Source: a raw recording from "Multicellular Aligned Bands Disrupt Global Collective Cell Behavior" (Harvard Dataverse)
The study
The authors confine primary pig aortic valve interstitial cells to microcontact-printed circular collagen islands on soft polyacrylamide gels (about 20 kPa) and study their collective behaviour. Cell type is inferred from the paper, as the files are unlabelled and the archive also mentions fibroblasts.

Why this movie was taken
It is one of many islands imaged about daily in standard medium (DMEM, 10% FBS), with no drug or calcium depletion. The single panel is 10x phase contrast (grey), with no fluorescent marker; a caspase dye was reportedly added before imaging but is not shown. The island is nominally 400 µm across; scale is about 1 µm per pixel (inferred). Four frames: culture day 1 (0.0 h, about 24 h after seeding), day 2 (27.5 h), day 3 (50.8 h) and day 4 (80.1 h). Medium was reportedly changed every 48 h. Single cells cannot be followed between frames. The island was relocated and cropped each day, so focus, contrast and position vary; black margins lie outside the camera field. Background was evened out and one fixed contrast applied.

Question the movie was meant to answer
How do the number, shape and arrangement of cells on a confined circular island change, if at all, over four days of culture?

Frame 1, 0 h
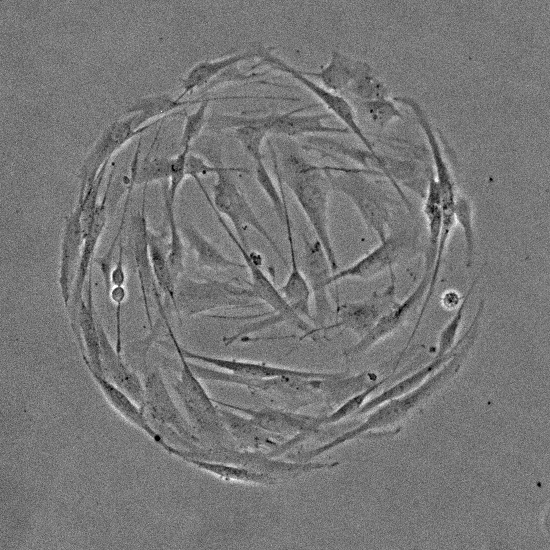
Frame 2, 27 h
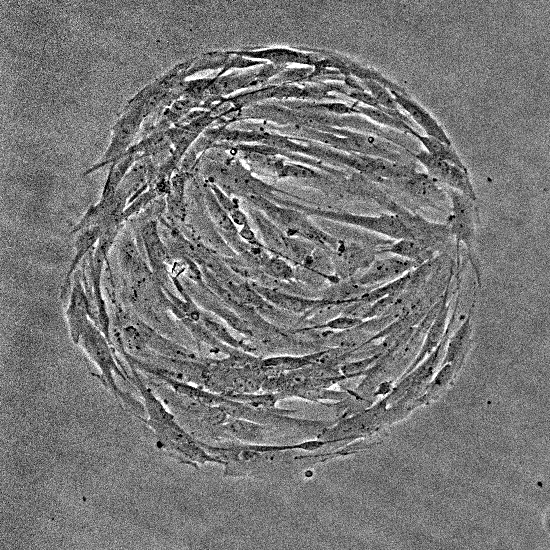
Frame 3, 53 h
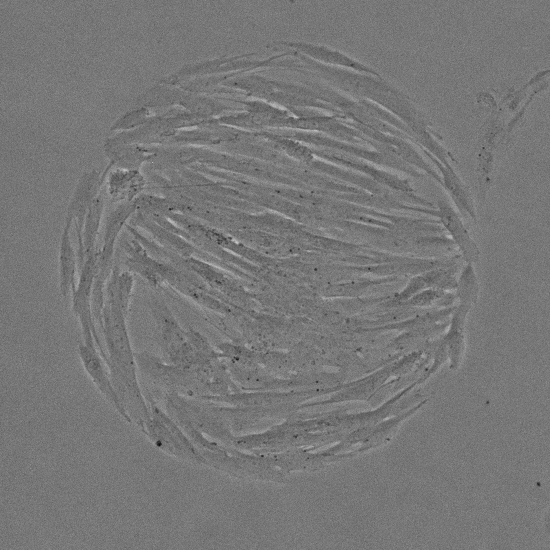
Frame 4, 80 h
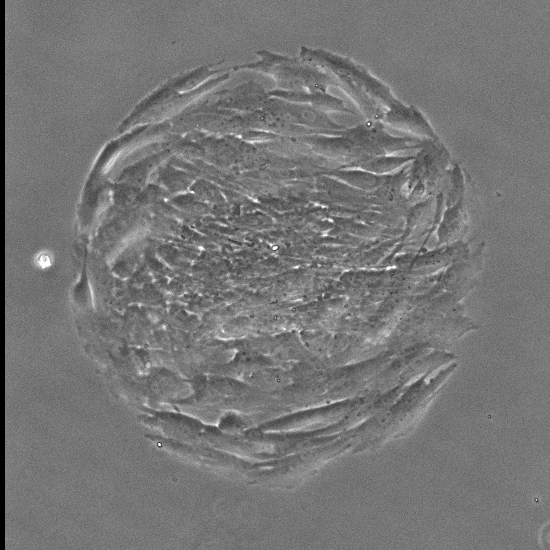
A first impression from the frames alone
The edge frays where cells meet it end-on and holds where they run along it. Seen: at 80 h the left rim band is broken and the right rim is ragged, with an edge about 10 µm further in (earlier notes) and pointed processes reaching back toward the boundary. Top and bottom rims, lined by tangential cells, stay largely smooth. Inference: tension along the common axis loads the two end-on rims most, so adhesions there may fail first. That would make cell orientation a predictor of where a confined sheet detaches. A notch at the lower right, where the lower band ends in a point, could be the start of a tear; one sister island had already split by 51 h.

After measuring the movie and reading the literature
Cell sheet edge frays unevenly by day four
On a small round patch of heart-valve cells the edge looks rougher where cells point straight at it, but only 2 of 6 such places across four patches actually opened, and cell direction on one day did not predict where the edge pulled in by the next.

The decisive tests cannot be run here: there is no force map, adhesion marker or frame between days. The one that could be run, whether cell direction on day 3 predicts edge change by day 4, came out null in all three islands with four days.

Valve interstitial cells on a printed disc line up along its rim and, inside it, along a common axis. The first reader proposed that the edge fails where this axis meets it head-on and holds where cells run along it.

Half the picture is right. On day 4 the right rim is ragged, with pointed cell tips and a notch, and cells just inside it point at the edge. Roughness falls as cells become more tangential (r = -0.59). The sign holds over eight analysis settings, but only three reach p below 0.05. The left rim does not fit: on day 3 it carried a thick band of cells running along the edge, part of which is missing on day 4. Nor has the boundary clearly moved in: the largest inward change in any 30-degree sector is 5 um, within contour error. The main movie therefore shows fraying, which cell tips can produce by shape alone.

Across four islands, 2 of 6 end-on poles opened by the next visit. In 5-2 the upper-left pole, already end-on on day 3, became a saw-tooth notch up to 32-39 um deep, while its opposite end-on pole stayed closed. Island 24-1 split starting where its cells converged on the upper rim, yet also lost two tangential sectors. Roughness on day 4 is unrelated to angle in 5-2, and related in only two of eight settings in 6-2, where a flat recessed side present from day 2 suggests the print.

The best reading, at about 45%, is that contractile bands load their endpoints and a minority let go, while other sectors fail for other reasons. Shape alone and general late detachment remain serious rivals. Contrast and cropping could explain the stated 10 um shift, not the deep notches.

This is probably not new. The archive lists traction with banding, and I recall, unverified, that the source abstract reports raised traction at band ends, even to detachment; the paper could not be opened. The nearest paper I opened describes soft-substrate retraction and stable radial rims of fibroblasts on circular prints; related work covers peeling sheets and defect-triggered holes. A rule linking cell-edge angle to retraction would be the new part, and these islands do not support a strict one.

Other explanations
1. Shape alone: an edge of cell tips is jagged and an edge of cell sides is smooth, with no failure (about 30% as sole cause; for the main movie the likeliest). FOR: main frays without moving inward; 5-2 had an end-on gap near 285-300 deg on day 2 that was filled later. AGAINST: the 5-2 notch and 24-1 split are true loss of cover. 2. General late detachment or cell loss unrelated to angle (about 25%). FOR: tangential bands lost in main and 24-1; no prediction from one day to the next. AGAINST: the two deepest new openings with end-on cells sit at convergence points. 3. Irregular print: 6-2 has a flat recessed upper-left rim with tangential cells from day 2 on, and 24-1 a misprinted leg. Explains part of those two islands, not the new 5-2 notch. 4. Imaging, cropping and contrast: daily focus, contrast and rotation differ, and low contrast moves the contour by 10-20 um. This could produce the stated 10 um shift (about 70% likely) and can change the roughness score; it cannot produce the visible spikes or the 24-1 split. No projection or frame averaging is recorded; background division and fixed contrast could alter halos but not create notches tens of um deep.

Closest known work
Nearest paper opened: PMC8478414 (passages read). Same: contractile fibroblasts on 344 um circular prints; monolayers retract to the centre on soft substrates. Differs: on rigid prints the rim cells align radially at equilibrium while staying on the periphery, so end-on cells do not by themselves imply failure; no local angle-retraction score seen in those passages. It cites active dewetting (Perez-Gonzalez 2019, not opened). PMC13274700 (passages read): over-confluent fibroblast sheets peel from edges and contract anisotropically; differs: PDMS ridges, whole-sheet peeling. PMC13469578 (passages read): model in which nematic defects concentrate strain and start holes; differs: epithelial, interior holes. Source paper PMC10334361: not opened; record only. Left as possibly new: a quantitative rule from local cell-edge angle to later rim retraction, which these islands do not support in strict form.

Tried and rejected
First segmentation was loose and joined debris; replaced. Automatic speck registration was unreliable for day 4 and the sisters; main used three hand-picked specks. Automatic edge at lower-right of 5-2 day 4 was contaminated by the black margin and is not used; that edge was judged by eye. The strong day-2 main correlation comes partly from a contour failure at 350 deg; discarded. Other results against the reading: 5-2 day-4 roughness shows no relation (r = -0.01; 0 of 8 settings), though its local recess does (r = -0.22, p = 0.018); 5-2 has recesses in tangential rim near 165-170 and 190-200 deg; 6-2 day 4 recess r = -0.17, p = 0.25; main day-3 orientation against registered day-4 roughness r = -0.40, p = 0.09. Of the sister day-3 frames, 5-2 has p below 0.05 in 2 of 8 settings and 6-2 in 1 of 8 clearly, with a second at 0.050. 24-1 was aligned by fitting the day-3 outline inside the day-2 one, approximate and unlike the speck shift. p values are per island, uncorrected. Positive control: the edge method finds the visible 24-1 tears as recesses over 80 um deep.

